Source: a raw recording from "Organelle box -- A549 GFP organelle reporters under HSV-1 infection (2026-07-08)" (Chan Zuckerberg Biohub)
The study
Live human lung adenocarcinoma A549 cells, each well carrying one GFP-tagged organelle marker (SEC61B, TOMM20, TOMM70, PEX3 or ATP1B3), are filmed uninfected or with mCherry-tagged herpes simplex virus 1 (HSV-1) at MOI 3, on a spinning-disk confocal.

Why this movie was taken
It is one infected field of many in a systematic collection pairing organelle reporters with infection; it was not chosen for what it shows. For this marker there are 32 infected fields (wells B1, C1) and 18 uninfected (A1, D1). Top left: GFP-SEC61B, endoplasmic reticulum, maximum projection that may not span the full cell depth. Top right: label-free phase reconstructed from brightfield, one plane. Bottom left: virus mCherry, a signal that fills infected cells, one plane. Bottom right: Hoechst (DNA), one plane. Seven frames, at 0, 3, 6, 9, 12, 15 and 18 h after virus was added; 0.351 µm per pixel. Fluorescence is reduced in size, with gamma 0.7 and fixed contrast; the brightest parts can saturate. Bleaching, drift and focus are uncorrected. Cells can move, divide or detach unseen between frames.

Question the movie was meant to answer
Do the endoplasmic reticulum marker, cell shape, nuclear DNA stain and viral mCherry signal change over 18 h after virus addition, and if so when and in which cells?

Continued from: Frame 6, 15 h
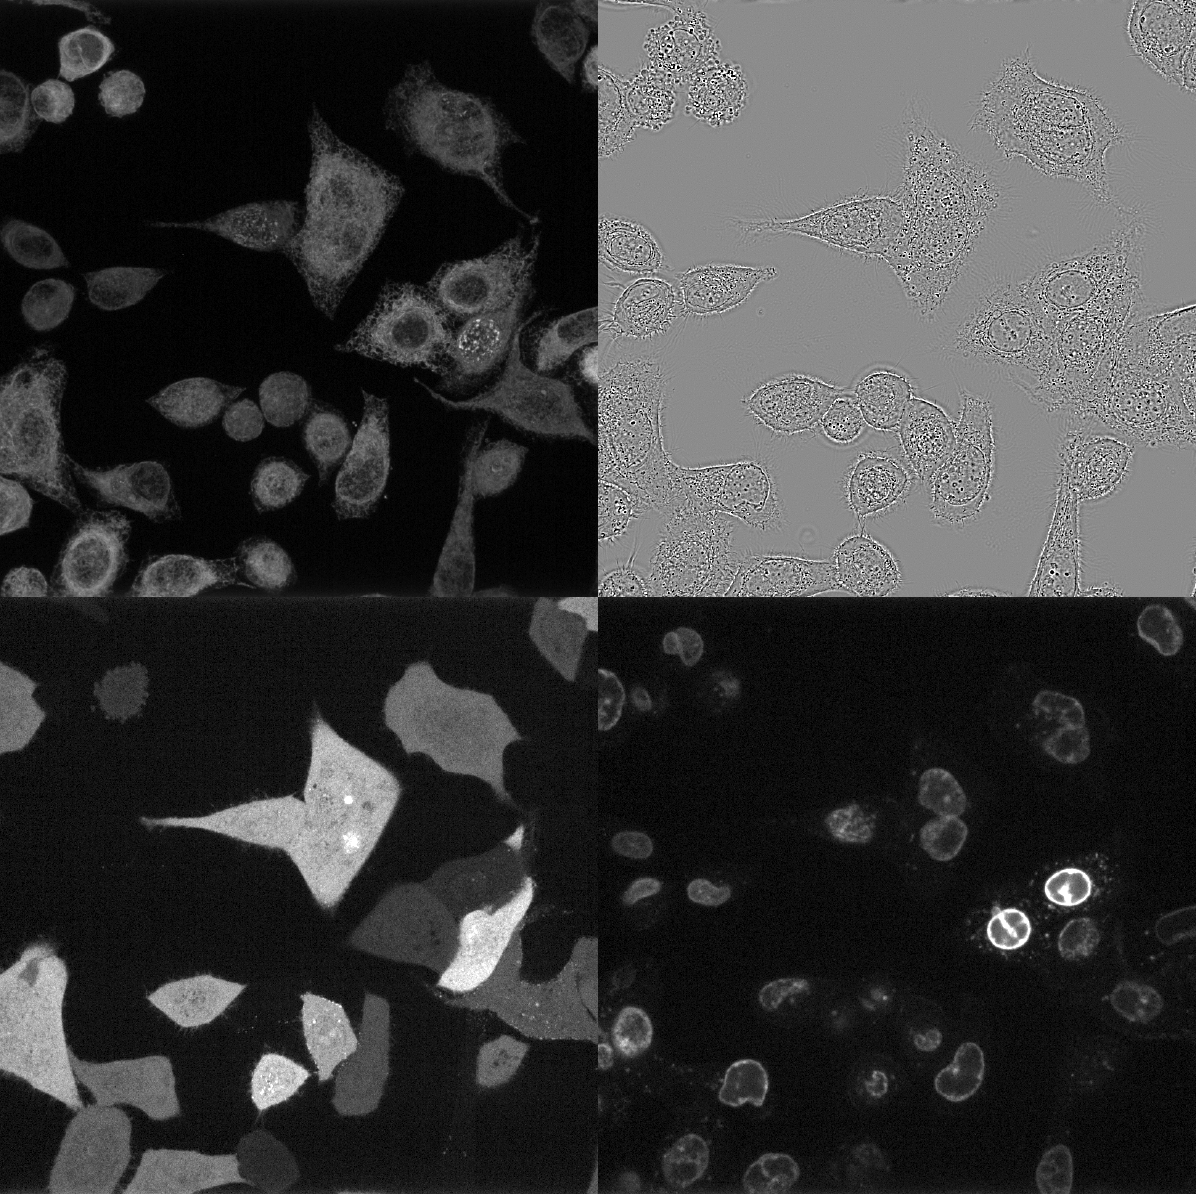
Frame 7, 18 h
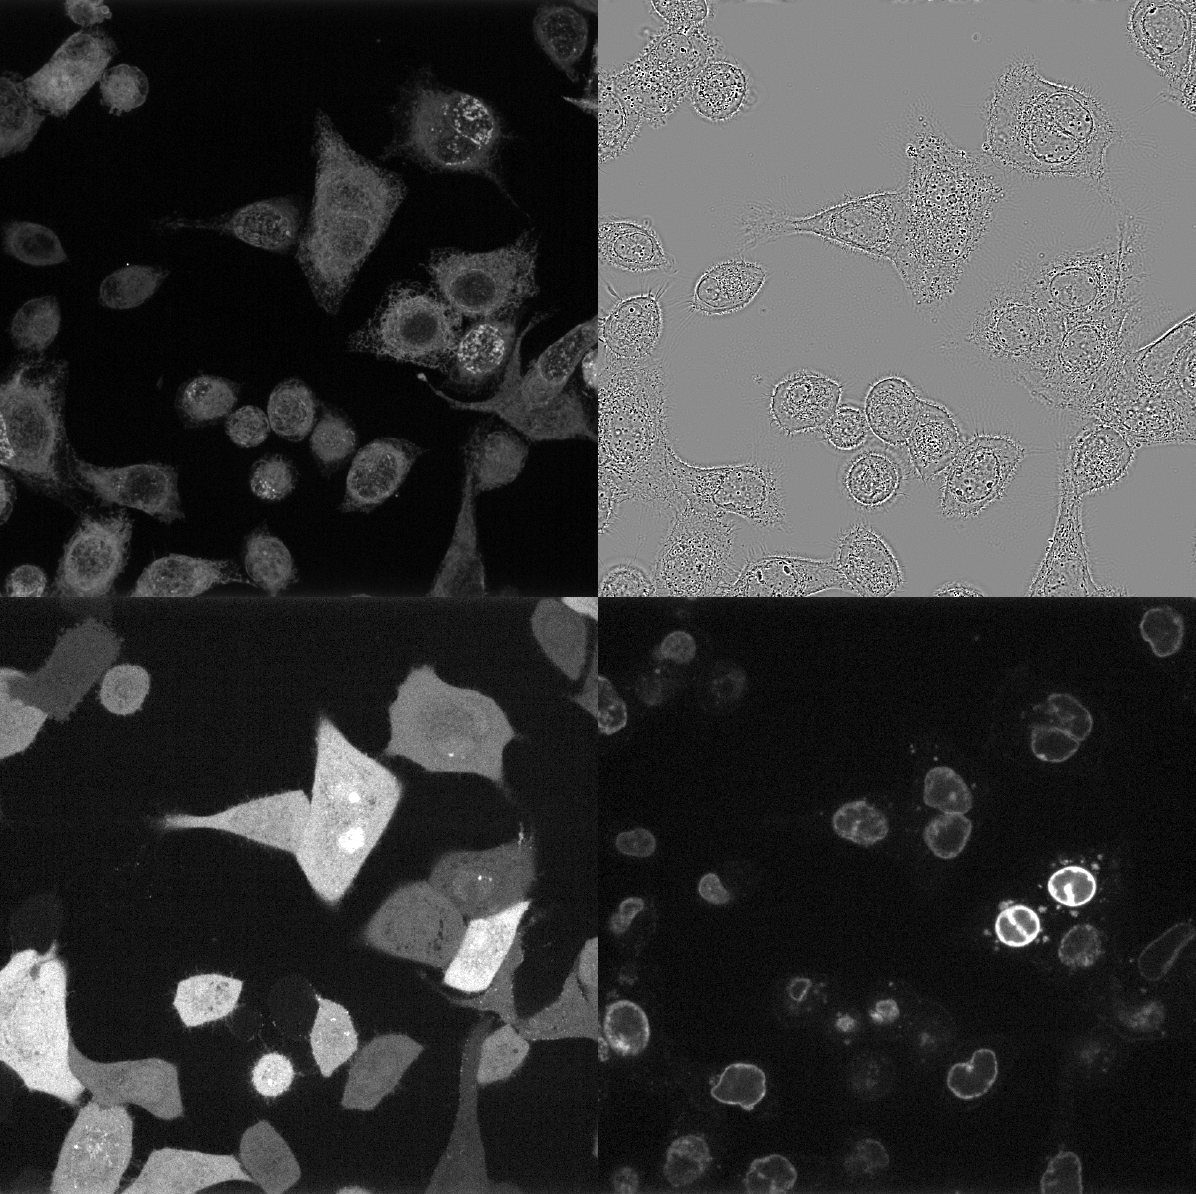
Late infection is reorganising ER membrane around the nucleus in more cells. The change is strongest in the upper-right binucleate cell, which now has bright GFP-SEC61B puncta and short curved strands over its nuclei, while its peripheral ER has dimmed by about 40%, far more than in the neighbouring two-nucleus body. Its mCherry-filled body has kept its area, so contraction cannot explain this. Smaller clusters of puncta have appeared in the shortened spindle and in a rounded bright cell. Viral remodelling of nuclear membranes is likely, though the projection cannot place the strands inside the nucleus. The two-nucleus body, positive earlier and far brighter, lacks such puncta although its larger nuclear mCherry patch has grown to about 51 µm², so reporter level does not predict ER change.

The strongly Hoechst-stained pair keeps brightening in mCherry, and one member gains small mCherry spots over its nucleus. Its DNA rim and bar persist, and the binucleate cell's rims have sharpened, supporting chromatin displacement by viral replication.

Shape remains reversible: one bright angular cell is a ball again, and the spindle has shortened. The two balls at the star-shaped cell's place are only faintly above background, and each holds a small, dense, bright clump of DNA, as in mitotic or dying cells. Some left-hand cells also stay at or near background, so infection is still uneven at 18 h.

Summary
HSV-1 turns the nucleus into a site of viral DNA replication and draws on the continuous ER–nuclear membrane system for glycoproteins and capsid exit. At 0 h, A549 cells are mostly spread, with lacy GFP-SEC61B and no detectable viral mCherry. Several contract by 3 h, and many are balls, ovals or spindles by 6 h, when one cell is clearly mCherry-positive and four other contracted cells are barely so. Three uninfected fields gain cell cover while this field loses it, so an early effect of virus exposure on adhesion is more likely than general stress. Reporter covers about a quarter of the cell area at 9 h, two thirds at 12 h and nine tenths at 18 h, while some contracted cells re-spread and others round again.

Hoechst moves to the rim in a few nuclei at 12 h and in about half by 15–18 h, probably because viral replication compartments push chromatin outward. SEC61B becomes compact with cell contraction but stays largely reticular until 15 h, when bright puncta appear over the nuclei of two cells. At 18 h the upper-right binucleate cell follows strongly, as its peripheral ER dims, and a few others weakly. Infection remains uneven, with two balls only faintly positive and some left-hand cells at or near background.

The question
Mostly yes. All four features change. Shape changes first (3–6 h, many cells), then mCherry rises (one clear cell at 6 h, a subset at 9 h, most from 12 h). DNA rims are clear in at least two cells at 12 h and widespread at 15–18 h, including in the strongly Hoechst-stained pair. SEC61B changes independently of cell shape only late, in the compact and tapered cells at 15 h and chiefly the binucleate cell at 18 h. Two other infected fields also lose cell cover, gain reporter and develop rims. Uninfected fields stay spread without reporter, and rims are rare in the two measured, so these three changes go with infection. Uninfected cells also dim overall in GFP, so average SEC61B loss is not evidence of infection. The 3 h gaps hide transitions, and single-plane DNA and uncorrected bleaching limit claims about dimming.

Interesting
1. The three most strongly Hoechst-stained cells express reporter late or barely: the pair becomes clearly positive only at 15 h, and the star-shaped cell apparently becomes a ball that is negative at 12 h. The next strongest, a small left-hand oval, is still negative at 18 h, but the large left-hand cell stains strongly too and becomes one of the brightest. Dye loading might slow viral transcription, or low dye efflux or cell-cycle state might matter. Low confidence. Vary the Hoechst dose and score reporter onset across fields.

2. SEC61B puncta do not follow mCherry level: the bright two-nucleus body lacks them at 18 h, while the dimmer binucleate cell has them. Membrane remodelling may depend on infection stage or nuclear egress more than on reporter amount. Moderate confidence in the mismatch. Test with z-stacks, lamin and capsid labels, electron microscopy and egress mutants.

3. The star-shaped cell's large ball at 12 h is replaced by two balls at 15 h that share the same faint mCherry and dense DNA at 18 h. It may have divided, or split while dying, with little viral expression. Low to moderate confidence, because the 3 h gap could hide a cell moving in. Film at minutes per frame with a mitotic or caspase marker.

4. The two-nucleus body gains growing mCherry patches over both touching nuclei at 15–18 h. They could be viral compartments or reporter aggregates, matched because fused cells share cytoplasm. The patches are clear; fusion is uncertain. Test with ICP8 staining, photobleaching across the body and fusion-defective gB mutants.

